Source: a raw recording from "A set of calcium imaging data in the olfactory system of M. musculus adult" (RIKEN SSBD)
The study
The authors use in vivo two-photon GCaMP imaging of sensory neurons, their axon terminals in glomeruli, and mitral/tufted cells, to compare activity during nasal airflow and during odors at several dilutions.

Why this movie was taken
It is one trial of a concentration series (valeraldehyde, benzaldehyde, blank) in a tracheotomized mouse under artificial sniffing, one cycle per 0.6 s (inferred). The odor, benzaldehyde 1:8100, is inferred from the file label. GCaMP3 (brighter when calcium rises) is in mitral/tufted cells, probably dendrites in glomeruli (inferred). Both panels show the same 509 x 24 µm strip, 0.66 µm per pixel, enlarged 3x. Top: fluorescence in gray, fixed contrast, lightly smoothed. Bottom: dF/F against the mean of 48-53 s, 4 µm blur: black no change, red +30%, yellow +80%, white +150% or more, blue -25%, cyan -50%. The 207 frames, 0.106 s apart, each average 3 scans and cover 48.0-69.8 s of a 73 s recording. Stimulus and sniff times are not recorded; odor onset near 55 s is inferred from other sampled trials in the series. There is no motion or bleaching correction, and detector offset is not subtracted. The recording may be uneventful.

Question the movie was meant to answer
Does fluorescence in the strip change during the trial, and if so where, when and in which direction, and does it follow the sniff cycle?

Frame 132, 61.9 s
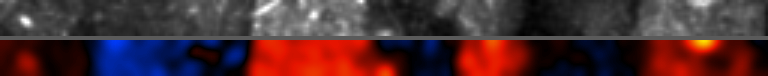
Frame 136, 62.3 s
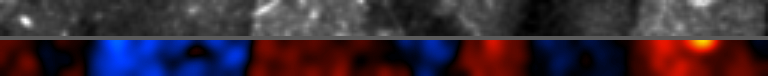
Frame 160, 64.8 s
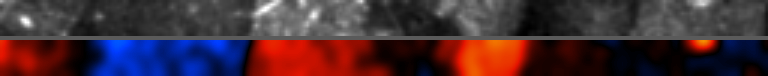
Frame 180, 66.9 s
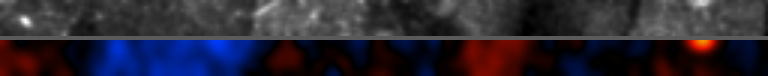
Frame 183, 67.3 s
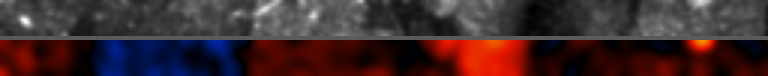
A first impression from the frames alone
Airflow response is enhanced for at least 8 s in a glomerulus silenced during odor, outlasting the rebound in another suppressed glomerulus. The frames show this domain swinging about 10% with sniffs before odor and only 2-3% during it, then bursting to about 31-45% on nearly every sniff from 62 s to the last frame, with troughs also raised to about 10-15%. Thin-process tufts rebound just as strongly at first (about 42%) but return to near pre-odor size by about 67 s. A rebound lasting more than a dozen sniffs is long for simple release from fast inhibition. Guesses include raised intrinsic excitability, lasting disinhibition, or receptor neurons recovering with a stronger mechanical response. It could work as a short trace of which odor was just absent.

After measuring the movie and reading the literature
A glomerulus silenced by odor rebounds for seconds
In one trial in one mouse, a smell-processing unit that went quiet during weak benzaldehyde came back with sniff-by-sniff signals about twice their earlier size for at least 8 seconds, which looks like a published kind of after-effect, and stronger odor made it later and smaller rather than bigger.

What failed comes first. The rebound at this size was seen in 1 trial; a doubled swing in D repeats in 0 of 4 other movies. Only 1 of 7 odor-suppressed domain-trials doubles its swing, and doubling also occurs in 5 excited ones. Swing and level are coupled in D (r = 0.95), so a separate change in gain is not established. Cause, repeats of the same dose and airflow could not be tested.

What is seen is clear. Domain D, beside the darkest gap, is probably a mitral/tufted glomerular tuft (inferred). Before benzaldehyde 1:8100 it follows each 0.6 s sniff with a median swing of 12% dF/F. During odor it sinks about 11% and the swing falls to 3%. From 62 s to the last frame, 12 of 12 cycles swing 21-34%, above every pre-odor cycle, with troughs raised 10-17%. The bright-process tuft decays with a time constant of 4.5 s (3.3-5.4), D with about 31 s, poorly bounded (11-197). But the tuft was barely suppressed, so the pair is not matched.

Drift, focus and airflow explain it poorly: a static spot moves at most 0.2 pixel, D's texture is preserved, the gap barely changes, and G2's sniff response shrinks to a third while D's doubles. G1 and G6 levels are also raised after odor, so the raised level is not unique to D. Averaging three scans cannot create the effect: sampling alters a constant sniff signal by about 6% at most. The excerpt ends at 69.8 s, so the true duration is unknown. Colour display and unsubtracted offset limit absolute percentages.

At 1:300 the rebound is delayed to about 63 s and smaller (ratio 1.45, 5 of 12 cycles). At 1:100 recovery comes near 65 s and the median swing is below baseline. Valeraldehyde 1:8100 gives a late rise (1.81) after weak suppression; blank changes little. Lingering odor or a still-active inhibiting glomerulus may delay release at high dose (inference). Spontaneous gain changes remain possible.

The best explanation is an offset aftereffect, opposite in sign to G2's post-odor depression. The Tuft domain agrees: suppressed then enhanced at 1:8100, excited then suppressed at 1:300. Disinhibition, intrinsic rebound and sensory recovery are not separable; a sensory origin is open.

The source paper could not be read. The nearest paper opened, PMC13066794, reports inverted, seconds-long OFF responses in mouse mitral/tufted glomeruli. Only the per-sniff measure and the dose order, in one domain and three single trials, are left as new. The odor-trace function is speculation here.

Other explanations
1. Spontaneous slow state or gain fluctuation of D: for, isolated bursts before odor (54.1 s) and in the blank (67.4 s), a late rise in valeraldehyde (ratio 1.81) despite weak suppression, and one trial per dose. Against, onset at odor offset and 12 of 12 cycles. About 15%.
2. Residual low-level odor exciting D: for, recovery is later at higher dose, and G1 and G5, excited by odor, keep large swings after 1:300 and 1:100 (ratios 2.4-6.4), consistent with lingering odor. Against, D is suppressed at all 3 benzaldehyde doses seen and G5 is back near baseline when D is high. A lower dose was not tested. About 8%.
3. Focus or lateral drift: against, static spot at most 0.2 px, structure r = 0.979, gap swing 0.048 to 0.060-0.065, abrupt start, and the adjacent blob near or below baseline at 62-66 s. For, that blob later rises to +0.09 (66-69.8 s). About 4%.
4. Stronger airflow after the valve closes: against, G2 swing falls to 0.33 of baseline and Tuft returns to near its pre-odor swing while D stays high; no such increase in the blank. For, no flow trace exists, and G1, G5 and G6 swings are mildly up (1.2-1.3). About 3%.
5. Bleed from neighbours: against, D falls while G5 rises and the reverse, and the extra signal is largest in the middle and left of D, away from G5.
6. Indicator nonlinearity: a raised calcium level could enlarge each swing without a larger airflow response. The coupling (r = 0.95) allows this; it is a reading of the same aftereffect, not an alternative to it.

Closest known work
Nearest, PMC13066794 (opened): glomerular mitral/tufted calcium imaging in mice plus locust recordings. OFF responses are anticorrelated with ON responses and persist for seconds; it names rebound excitation of glomeruli after suppression. Same: cell type, direction, seconds-long persistence, trace of a recent odor. Differs: in the passages read, no measurement of sniff-locked amplitude under artificial sniffing; it says scaling across concentrations remains to be tested. Left as new: per-sniff swing in one domain, and its dose order in three single trials.
PMC3578271 (opened): juxtaglomerular neurons inhibited by odor, 4 of 7 with rebound spiking above baseline after offset. Same: rebound after suppression. Differs: single interneurons, variable magnitude.
PMC3761593 (Patterson et al. 2013, odor afterimage in the bulb): tried, not in the open collection; known only from citations.
PMC8059884 (opened): mitral/tufted suppression nearly always accompanied by reduced glutamate input; rebound not found in passages read.
PMC6397952 (opened): mitral/tufted cells responding to concentration decrements, on a single-sniff scale.
PMC5719977 and PMC7335155 (opened): adaptation to backgrounds and sensory-neuron antagonism; no matching rebound in passages read.

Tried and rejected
Rebound growing with suppression depth across benzaldehyde doses: fails. Suppression deepens (-0.11, -0.13, -0.16) while the level at 62-66 s falls (+0.28, +0.12, -0.09).
A gain change independent of level: not established (swing-level r = 0.95; offset lowers the relative ratio to 1.32-1.86).
A doubled swing as a mark of suppressed domains: 1 of 7 suppressed domain-trials. A doubled swing also occurs in 5 domain-trials excited by odor (G1 and G5 at 1:300 and 1:100, G6 at 1:100).
D driven by release from one other domain: correlations change sign between trials.
A general inverse rule: not significant.
Registration around D: shifts of 1-2 px follow its own brightness pattern while the static spot does not move.
Opening the intermediate dose (file 5): not allowed.

